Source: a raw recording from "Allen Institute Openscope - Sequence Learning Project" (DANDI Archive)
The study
Head-fixed mice on a running wheel passively watch three 2 s greyscale natural movie clips (A, B, C) while a multi-plane two-photon microscope images four visual cortical areas at two depths each. Random-order sessions precede and follow training on A-B-C. The project asks whether cortical neurons come to predict a learned sequence, and whether this is common to several areas.

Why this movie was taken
It is one of many recordings, not chosen for what it shows. Awake male mouse 703100 (143 days, Cux2-CreERT2;Camk2a-tTA;Ai93(TITL-GCaMP6f)) has three earlier training sessions on record; this is 41 min into a random-order session. Anteromedial visual cortex (AM), 260 µm deep. GCaMP6f in upper-layer excitatory neurons brightens when a cell fires. Left: fluorescence. Right: the same field as dF/F against each pixel's median in this clip, black 0%, white +77%; flickering speckle is noise. 161 frames over 59.58 s, about 0.37 s apart, each averaging 4 raw frames; motion-corrected, cropped, shrunk, smoothed. Pixels 1.2 µm. Stimuli change every 2 s; onsets include A -1.2, grey 0.8 and 2.8, A 4.8, B 6.8, C 8.8 and 10.8, grey 20.9, 40.9, 42.9, 48.9 and 58.9 s. Mean running speed is 17-30 cm/s per 3 s bin.

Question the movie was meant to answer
Which cells change in fluorescence, when, and is there any relation to the clips, grey screen or running?

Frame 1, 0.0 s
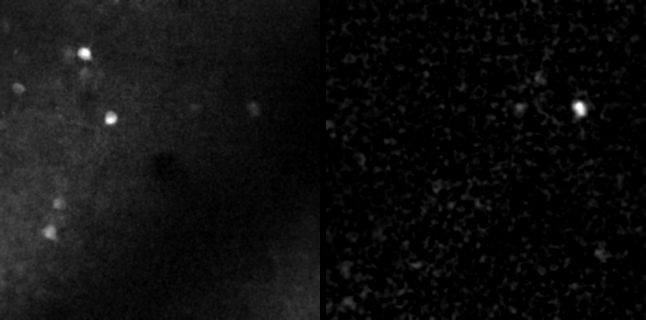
The system is a patch of upper-layer cortex in AM, a higher visual area that receives input from primary visual cortex and, in other studies, often carries running-related signals too. Its excitatory neurons combine feedforward visual drive, recurrent input and feedback, with local inhibition keeping firing sparse. When a neuron spikes, calcium enters through voltage-gated channels and binds GCaMP6f. The signal rises quickly and decays over several hundred milliseconds, so it reports recent firing rather than single spikes. The experiment asks whether these cells follow particular clips, the grey screen or running, and whether they carry expectations from the learned A-B-C order now that clips come at random.

The mouse is running and clip A has been on for 1.2 s. Activity is sparse: one neuron is strongly above its own median, near the top of the dF/F scale, and a neighbour is weakly raised. The active cell is only modest in raw fluorescence, whereas the two brightest somata show no dF/F increase, so their brightness is their usual level, probably reflecting high indicator expression or resting calcium. The broad dim region is probably shadowed by overlying vessels, which could hide weak cells. The active cell's rise began before the recording, so one frame cannot tie it to clip A.

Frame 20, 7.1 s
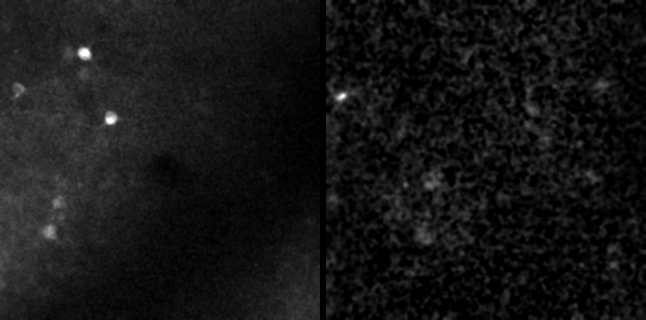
Firing passes through a small set of neurons while the network stays sparse. The first active cell fades by 1.1 s and is gone by 2.2 s, spanning the change from clip A to grey, while a moderately active second cell is up from about 0.7 to 3.4 s. A third rises at 1.9 s, 1.1 s into grey, and stays strong to about 4.1 s, across the start of a second grey period. This fits a grey or clip-offset response, but one episode could also be spontaneous or recurrent firing. Two neurons flanking a constantly bright soma then peak in turn, one at 4.5 s in late grey and one at 5.2 s, 0.4 s into the new clip A, where early visual drive is possible. The first cell stays silent at 6.0 s, again 1.2 s into A, so it does not respond reliably at that moment in the clip. Continuous running alone does not explain this turnover.

At 7.1 s, just after B begins, fluorescence rises by about 3-7% across the whole field, which fits shared neuropil drive. A spot at the edge of one resting soma brightens by about 30% while nearby somata keep their outlines, so it is probably a local calcium event in a dendrite rather than a shift of the tissue.

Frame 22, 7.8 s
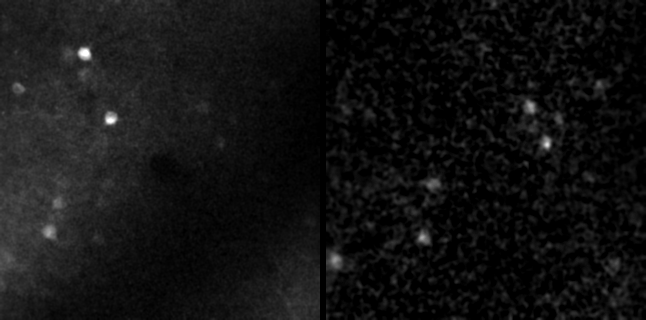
Several neurons become active together within the first second of clip B, a broader recruitment than the two or three active cells before. The diffuse rise at 7.1 s gives way to compact, soma-sized signals. By 7.4 s two neurons at the margin of the dim region and one in the opposite half of the field are clearly up. They remain up at 7.8 s, when another at the field's edge joins them. Some emerge faintly in raw fluorescence, so dim cells here can report firing, while the brightest somata again show no rise.

The spot at the edge of one resting soma is weaker at 7.4 s and gone by 7.8 s, as expected if a brief local calcium event ended. Neighbouring somata keep their outlines throughout, so movement is a poor explanation for the newly active cells.

Scattered cells probably share visual drive from B's opening, with later ones perhaps following later features or recurrent input. One presentation cannot separate this from a spontaneous or arousal-linked burst, and nothing yet shows prediction of the sequence.

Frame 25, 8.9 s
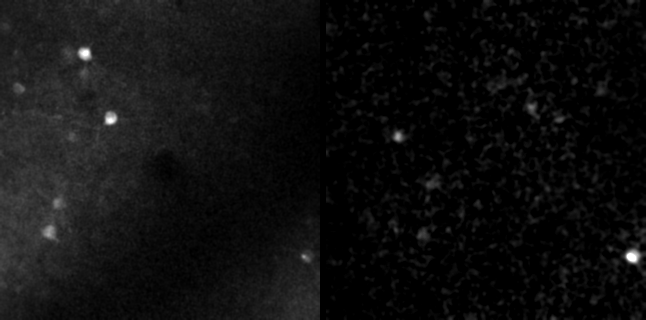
Clip B's burst breaks up cell by cell, and the active set turns over while B is still playing. One of the strongest early cells dims by 8.2 s and the field-edge cell has nearly gone by 8.6 s. Meanwhile a new neuron rises between two earlier ones at 8.2 s, and two more are up at 8.6 s. This staggering probably reflects different preferences for successive movie features, with inhibition and GCaMP decay ending each response, though recurrent or spontaneous firing could look similar.

By 8.9 s most have faded, but a neuron beyond the dim region is strongly active and visible in raw fluorescence, suggesting a brief spike burst. Its rise is already detectable at 8.6 s, apparently before C starts at 8.8 s, so C's onset probably did not trigger it. The clips happen to have run in the trained A-B-C order, which makes anticipation possible, but late-B drive or spontaneous firing fits equally well, and frame averaging blurs the timing.

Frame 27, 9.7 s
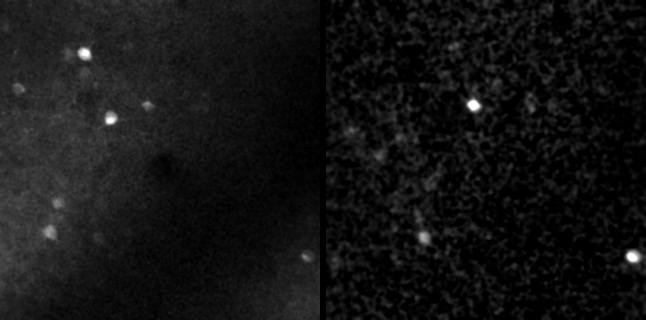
Clip C now recruits a new neuron abruptly, while other activity carries over from B. A neuron beside one of the constantly bright somata is silent at 8.9 s, faintly raised at 9.3 s, then more than doubles its raw fluorescence by 9.7 s, 0.9 s into C. So abrupt a rise suggests a spike burst, probably driven by a feature inside the clip rather than its onset. A second cell, one of those recruited early in B, dips at 8.9 s and climbs again more gradually, as if its firing were building up.

The neuron beyond the dim region stays near twice its resting raw fluorescence from 8.9 to 9.7 s. GCaMP6f should have decayed noticeably by now, so it is probably still firing, which makes my "brief burst" too short. Its firing spans the change from B to C, so it is not tied to one clip.

The background also rises slightly from 9.3 s, without obvious soma distortion. Visually driven neuropil is plausible, but a small brightness or focus change is not excluded.

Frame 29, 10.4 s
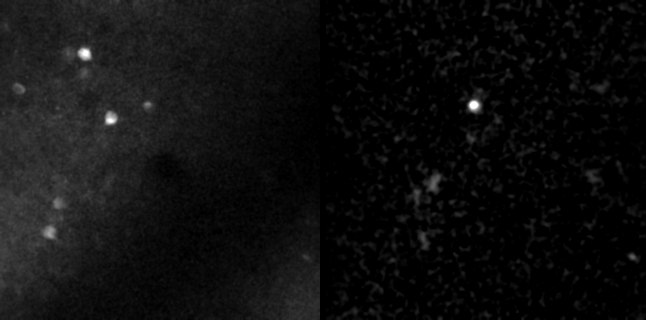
Activity narrows to one strongly firing neuron during the second half of clip C, as the other two active cells shut down without any change of stimulus. The neuron beyond the dim region falls from the top of the scale to a weak signal by 10.1 s and is nearly gone by 10.4 s. GCaMP6f can drop this fast once spiking stops, so this supports sustained firing until about 9.7 s. The gradually rising cell also fades, so its build-up did not lead to a strong response.

The neuron recruited at 9.7 s loses only about a fifth of its raw signal by 10.4 s, while the other cell lost most of its signal within one frame. It is therefore probably still spiking, perhaps following a lasting feature of C or recurrent drive.

The background rise subsides, leaving faint irregular patches. These could be dendrites and neuropil or slight focus changes; they lack clear soma outlines, so I would not count them as newly active cells.

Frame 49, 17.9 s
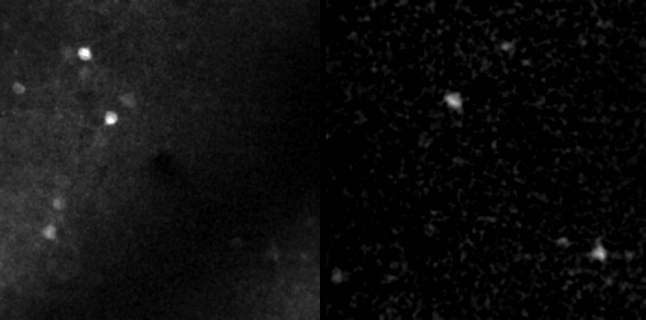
The network gives its first hints of repeatable drive during second showings of C and B, then returns to sparse turnover. At 11.5 s, 0.7 s into the second C, the neuron beyond the dim region has brightened again after nearly falling silent, and the neuron recruited at 9.7 s is still strong. Both were active about this far into the first C, so a shared C feature may drive them. However, the first neuron began firing before that earlier C, and the second never fell silent between the two.

B returns at 12.8 s. After a lull at 13.0 s, at least five scattered neurons rise together at 13.4 s, 0.6 s into the clip. Two of them had been active in the first B, and one of the earliest dim-margin cells of that B is weakly up at 13.8 s. B's opening therefore probably recruits an overlapping but variable set.

Firing then moves through other cells. One neuron is strong at 15.3 s, 0.5 s into A, and gone by 16.8 s. One in the dim region is clipped from 15.6 s, stays raised into the next B and fades by 17.9 s as a neighbour lights up. Neighbouring neurons can thus fire at different times, consistent with distinct tuning; ongoing running alone does not explain such turnover.

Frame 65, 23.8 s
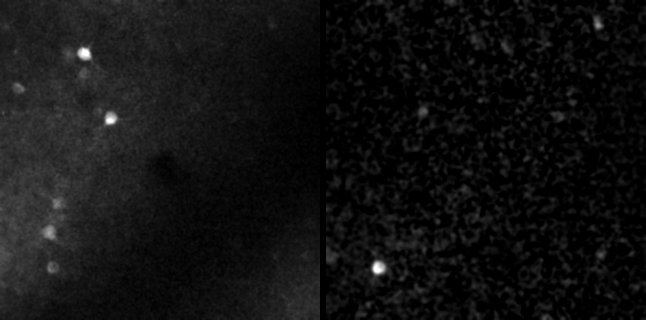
One neuron fires in two separate episodes as the rest of the network stays sparse, so this cell can be re-engaged quickly. It is silent at 20.9 s and already clipped at 21.2 s, about 0.3 s into grey, decays to a weak signal by 22.7 s while grey continues, then is strong again at 23.8 s, 0.9 s into B. The trough argues against a single slow calcium decay. The first rise could be a fast clip-offset response, but grey alone cannot explain both. In raw fluorescence its soma has a darker centre, consistent with GCaMP6f kept out of the nucleus.

Beforehand, the two neurons flanking a constantly bright soma are up together at 18.2-19.0 s, late in B and into C, and then fade, leaving near silence at 19.7 s. Two other neurons rise at 20.1 s, 1.3 s into C, and are still up as grey begins, so grey did not start them; drive from C or spontaneous firing is likelier. They are quiet by 21.2 s.

At 23.8 s the background also rises weakly and another cell appears. Shared neuropil drive is possible, as is slight tissue movement, but neither alone explains the strong compact soma signal.

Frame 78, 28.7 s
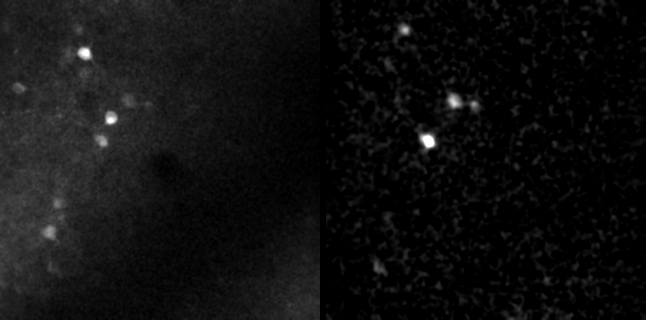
The network falls nearly silent, then recruits several neurons together, while the cell that fires in episodes goes through further cycles. That cell's raw signal has fallen by more than half at 24.9 s and rebounds at 25.3 s, 0.4 s into C, so it fires a new burst rather than holding steady. It is weak at 26.1 and 27.2 s, fires strongly at 27.6-27.9 s in the next C, and is nearly off by 28.7 s. Its restarts fall at different points within grey, B and C, so changing visual input, recurrent drive or intrinsic bursting are all possible.

After that second C begins at 26.9 s, a neuron at the field's edge is already strong at 27.2 s and fading by 27.9 s; it may have started before the change. A neuron beside a constantly bright soma fires in two steps, up at 27.6 s, lower at 27.9 s and at the top of the scale by 28.7 s. Its flanking partner rises with it at 28.7 s, as at 18.2-18.6 s, which hints at shared input. Another neuron peaks at 28.3 s, 1.4 s into C; it was also up 1.3 s into an earlier C at 20.1 s, but not in the C at 24.9 s, so any C response is unreliable. Steady running alone cannot explain this staggering.

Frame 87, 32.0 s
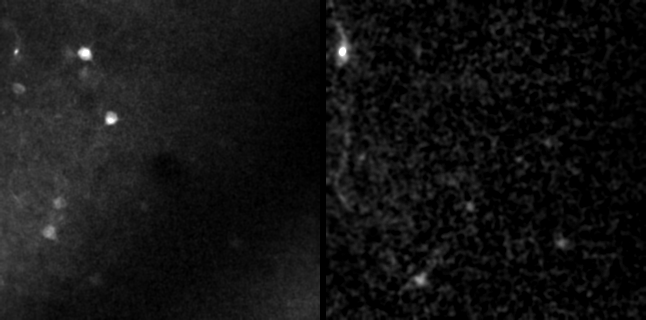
The recruited group shuts down into near silence, then calcium appears in neuronal processes as well as somata. The cell beside the constantly bright soma fades in steps, still strong at 29.0 s, moderate at 29.8 s and barely visible at 30.5 s, while its two neighbours fade sooner. This fits spiking tailing off plus indicator decay. Only one weak cell is up at 30.9 and 31.3 s, so the 30.9 s stimulus change brings no prompt population response.

At 29.8 s a strong spot smaller than a soma lights up beside a resting cell and is gone by 30.5 s. At 32.0 s another, at the field's edge, sits on a long thin process, and a weak soma elsewhere shows an oblique branch. These are probably dendrites, loaded with calcium by backpropagating spikes or local dendritic events; an axon is also possible. The background rises too, so a slight depth shift may have exposed the process, although the bright somata keep their outlines.

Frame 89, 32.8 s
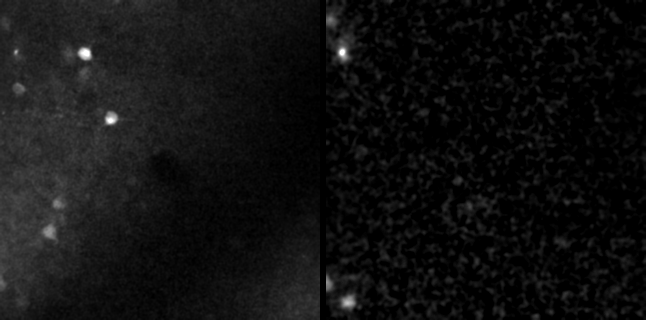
Calcium stays concentrated in the small spot at the field's edge while the long process beneath it goes quiet. The spot broadens and gains a halo at 32.4 s, then shrinks but remains strong at 32.8 s, so its calcium probably kept entering beyond 32.0 s. The process is only a faint trace at 32.4 s and lost by 32.8 s. Thin processes clear calcium quickly, but the background falls too, so a return from a slight depth shift could also hide it. The spot's persistence makes that shift alone a poor explanation for its signal. It could be a dendrite crossing the plane or the edge of an active soma.

Firing also moves between cells: the soma with the oblique branch drops out by 32.4 s, as two neurons near the adjacent field corner rise and are clearer at 32.8 s. Their onset, about 1.5 s after the 30.9 s change and before the next at about 32.9 s, fits late-stimulus or recurrent drive rather than an onset response.

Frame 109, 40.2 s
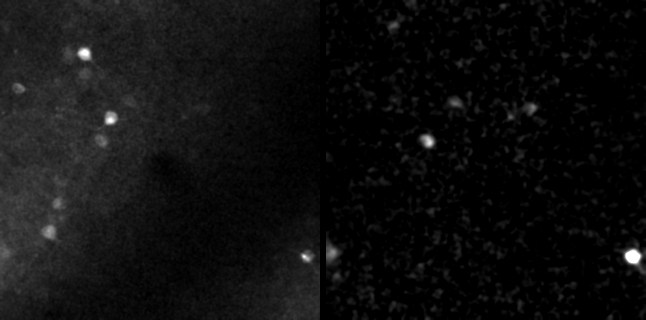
Several neurons rise together as A is shown again, and the neuron beyond the dim region, the one active around the earlier C clips, is repeatedly re-engaged. At 33.1 s, about 0.2 s into the second of two successive A clips, that neuron is strong along with an edge neuron, a dim-region neuron and several weaker cells, the broadest co-activation so far. Early visual drive is possible, though the edge and dim-region cells were faintly raised before A restarted. The dim-region cell peaks at 33.5 s and lasts to about 34.3 s; it also fired from 0.5 s into an A clip at 15.3 s, so A may drive it.

The neuron beyond the dim region is nearly silent at 35.4 s, near the top of the scale at 36.5 s, weak by 37.6 s and strong again at 39.8-40.2 s, so separate spike episodes explain it better than slow calcium decay. Its peaks fall 0.2 s into A, 1.6 s into B and 1.3 s into A, so no single clip moment accounts for them. Around one constantly bright soma, two close neighbours fire at different times, one at 33.5 and 40.2 s, the other from 35.4 to 36.9 s, fitting distinct tuning or local competition through inhibition.

The small spot's calcium has cleared by 33.9 s. A field-wide rise peaks at 38.4 s with hardly any soma active, then several somata join at 39.1 s, 0.2 s into another A, one with an attached process. Neuropil drive is probable; a slight depth shift is not excluded.

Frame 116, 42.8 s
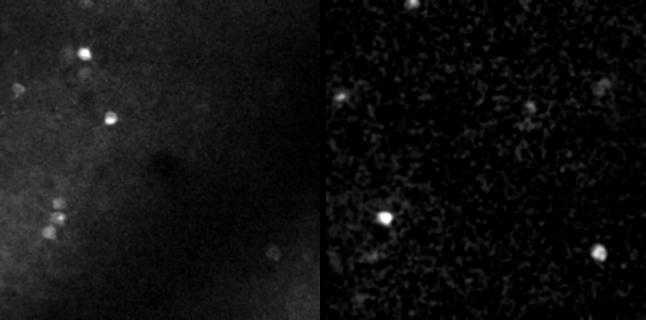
Firing passes between neighbouring neurons as the screen goes grey at 40.9 s, so the network stays active without movie features to follow. The neuron beyond the dim region is already losing raw fluorescence by 41.0 s while its dF/F is still clipped, which suggests its spiking began to wane before grey could act. It shrinks to a weak signal by 42.5 s. A close neighbour appears weakly at 41.7 s, peaks at 42.5 s and eases at 42.8 s, its soma showing a darker, nucleus-like centre. Its rise 0.8 s into grey fits a clip-offset or grey response, or recurrent drive. A neuron cut by the field's edge is also up from 41.3 s, so more than one cell starts firing in grey.

The cell near the constantly bright soma also fades from 40.6 s. At 42.8 s a neuron between two resting somata becomes strong within one frame. Nearly 2 s of unchanging grey had passed, so recurrent or spontaneous input is likelier than grey onset, and anticipation remains untested.

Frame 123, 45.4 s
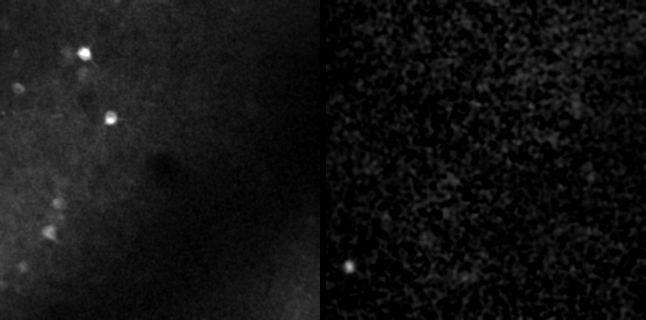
The network keeps generating strong bursts under uniform grey, since a second grey period follows directly at 42.9 s. The neuron between two resting somata intensifies at 43.2 s, and short processes emerge from its soma. They are probably proximal dendrites filled with calcium by backpropagating spikes. The clearest is fainter at 43.6 s and lost by 43.9 s, while the soma fades more slowly, weak at 44.7 s and gone by 45.4 s, as expected if thin processes clear calcium faster.

A nearby neuron flares within one frame at 43.2 s and is nearly silent by 43.9 s, so it probably fired a briefer burst. The cell that peaked at 42.5 s fires again at 44.3 s, 1.4 s into this grey. As these fade, a different neuron is up at 44.7 s and persists to 45.4 s; it began before clip A started at 44.9 s. Recurrent or spontaneous drive best explains this sequence.

The diffuse rise from 45.1 s follows A's onset, so stimulus-driven neuropil is likely, but fine processes newly visible beside the constantly bright somata suggest a slight depth shift as well.

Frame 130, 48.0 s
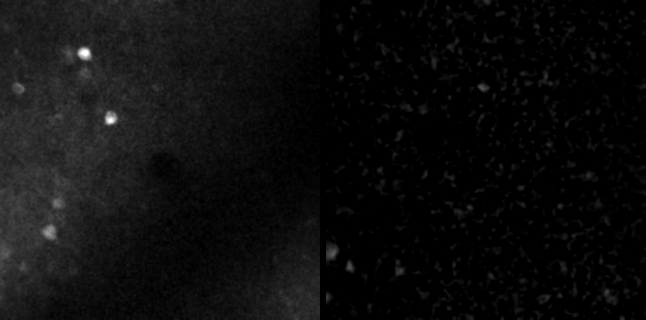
One neuron keeps firing across two stimulus changes while briefer responses come and go around it. First seen at 44.7 s, in late grey, it is still strong at 47.7 s in the second of two A clips, far longer than GCaMP6f decay after one burst, so it probably received repeated input not tied to one stimulus.

A loose group near the dim region rises weakly at 45.8 s, 0.9 s into A, and mostly fades by 46.2 s. Visual drive is possible, but the raised background leaves a small depth shift open.

At 47.3 s, about 0.4 s into the second A, two widely separated neurons flare together and become visible in raw fluorescence, with a third at the field's edge; all are weaker by 47.7 s. One of the pair also fired 0.5 s into an A clip at 15.3 s and weakly 0.2 s into A at 33.1 s, and the edge cell was up 0.8-1.5 s into A at 5.6-6.3 s. Early visual drive from A to brief bursts is therefore likely, although other A showings produced little in these cells.

By 48.0 s these cells and the persistent neuron have nearly gone quiet. Ending spikes can explain this, but the background also falls and weak patches appear near the field's edge, so a slight depth shift may exaggerate the drop.

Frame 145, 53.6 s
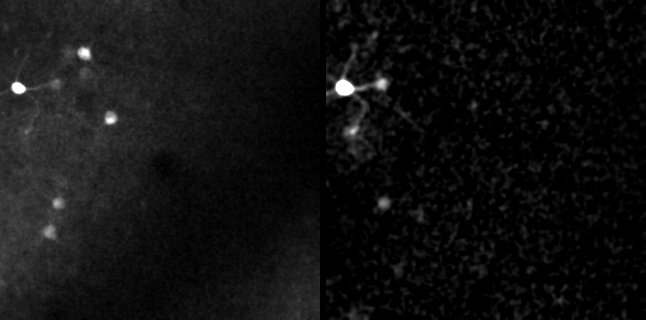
Two neurons fire intense bursts within about a second, and each lights up its dendrites, after a grey period in which firing again passed from cell to cell. The first is a soma that had rested unchanged. At 52.5 s, 1.6 s into C, it more than doubles in brightness and several long processes radiate from it. By 52.9 s the processes are almost back to baseline while the soma is still doubled, and it fades to a weak signal by 53.6 s, as expected if thin dendrites clear calcium faster.

The second, near the field's edge, rests as a dim ring with a dark nucleus and is flat through 52.9 s. It jumps at 53.2 s, 0.3 s into a second C, and by 53.6 s its soma is about three times its resting brightness, with processes up by about a third. These are probably dendrites flooded with calcium by backpropagating spikes, perhaps with dendritic calcium spikes. The bright swellings on two of them could be branches turning through the focal plane or neighbouring somata. Focus change cannot explain such somatic rises. C may have driven either cell, but neither fired in earlier C clips.

Beforehand, one neuron beside a constantly bright soma peaks at 48.4 s, before grey, and others at 49.2 and 49.9 s during it. The flanking pair then peaks together at 51.0 s, too soon after C's onset for C to be the main cause. This argues against one shared grey-onset response.

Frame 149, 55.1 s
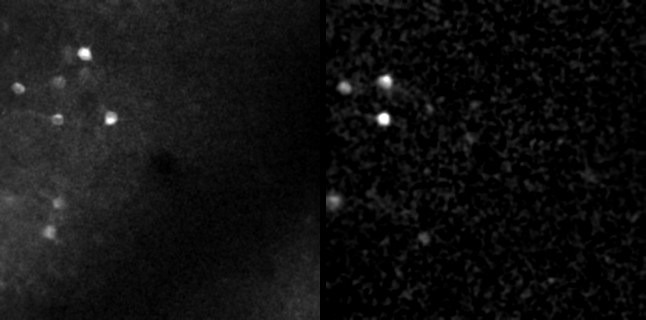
The intense burst ends and firing passes to other neurons. The bursting cell's processes largely clear by 54.0 s, while its soma stays clipped through 54.4 s, then shrinks to a weak signal by 55.1 s as its dark nucleus reappears. Thin dendrites, with more membrane per volume, would be expected to clear calcium faster; the soma's smooth decline suggests spiking stopped early, leaving mainly indicator decay.

Meanwhile a neuron near a constantly bright soma rises at 54.0 s, peaks at 54.4 s, 1.5 s into C, and is nearly gone by 55.1 s, with two weaker distant cells up only at 54.0-54.4 s. The first cell also fired 1.5 s into a C clip at 12.3 s, and one of the weaker ones fired 1.3-1.4 s into C at 20.1 and 28.3 s. A late feature of C probably drives them, although each skipped other showings of the clip.

At 55.1 s two neurons near the fading cell flare within one frame and another appears at the field's edge. B's onset at about 54.9 s is only just early enough to drive them, so earlier input remains possible. One lies almost where a dendritic swelling was, so that swelling may partly have been this neighbouring soma.

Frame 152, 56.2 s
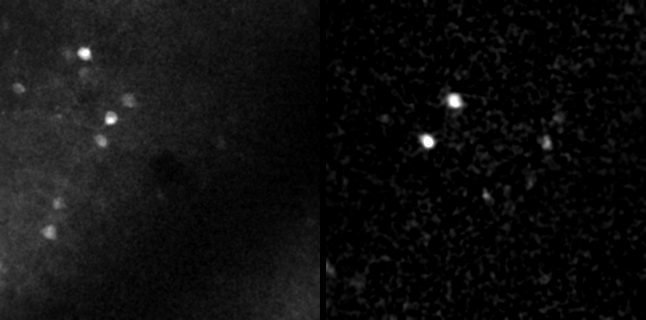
Firing hands over completely within about a second, from one local group to two neurons flanking a constantly bright soma. The pair that flared at 55.1 s is already weaker by 55.5 s and barely detectable by 55.9 s, so their bursts were brief and clip B, which began at about 54.9 s, did not keep driving them. The last of the intensely bursting cell's calcium also clears.

One flanking neuron is weakly up at 55.5 s and clipped by 55.9 s; the other is only faint at 55.9 s but clipped by 56.2 s, about 1.3 s into B. This stagger fits different preferences for successive features of B, or recurrent drive, better than a shared onset response. These two were also up together at 18.2-19.0, 28.7 and 51.0 s, at different points in B, C and the change from grey to C, so they probably share recurrent or state-dependent input rather than a preference for one clip.

A dim-region neuron jumps at 55.5 s, 0.6 s into B, and declines gradually, probably a brief burst followed by calcium and indicator decay. It was one of the first cells up in the opening B, at 7.4 s, and was weakly up at 13.8 s in the next, so B is a plausible driver.

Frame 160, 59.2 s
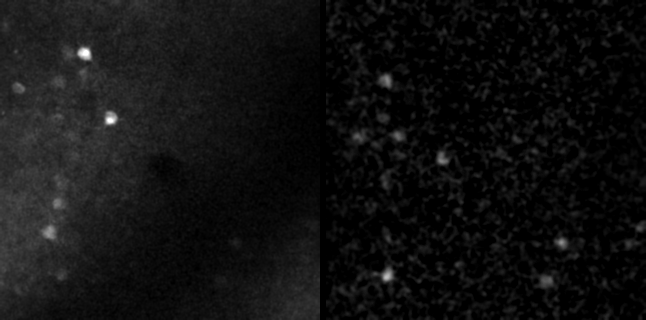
The network hands firing to single neurons again, then recruits a scattered group just as the screen turns grey. The two flanking neurons are already dimming at 56.6 s, before B is repeated at about 56.9 s, so their spiking probably ended within the first of these two B clips.

The dim-region neuron that jumped at 55.5 s has nearly faded by 56.6 s, flares again at 57.3 s and decays through 58.1 s. Both bursts come about 0.4-0.6 s into B. It has now fired at 0.4-1.0 s in four of eight B showings and clearly in no A, C or grey period, the most selective-looking response here, consistent with unreliable drive from an early feature of B. A second dim-region neuron peaks as this one fades and is still strong at 58.8 s, probably following a later feature or recurrent input.

At 59.2 s, about 0.3 s into grey, at least five neurons rise together, one with a partial ring consistent with GCaMP6f outside the nucleus. A shared clip-offset response is plausible, but earlier grey onsets lacked such a group. Late-clip drive or a slight depth shift remains possible, although the constantly bright somata hold their outlines.

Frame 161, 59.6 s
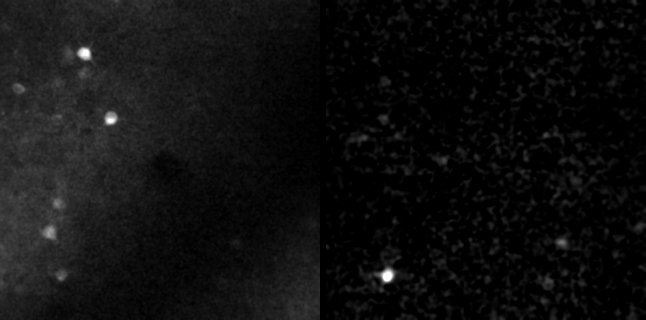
The scattered group collapses within one frame as a single neuron fires harder, returning the network to sparse activity about 0.7 s into grey. This neuron was already up at 59.2 s. It is now clipped in dF/F and clearly brighter in raw fluorescence, so it probably kept spiking into the grey period. A short stub on its soma, faint before and still present, is probably a proximal dendrite. Clip-offset drive fits, but input from the preceding B clip or recurrent firing could do the same, and earlier grey onsets gave no consistent group response.

Most of the other cells drop to near noise together, and one distant neuron fades more slowly. Weak, brief firing followed by fast GCaMP6f decay could explain this, but so shared a rise and fall makes a brief depth shift likelier than I allowed at 59.2 s. A focus change alone does not explain the strengthening cell. Each clip was shown only seven or eight times here, in random order, so the minute can hint at clip preferences but cannot show sequence prediction.

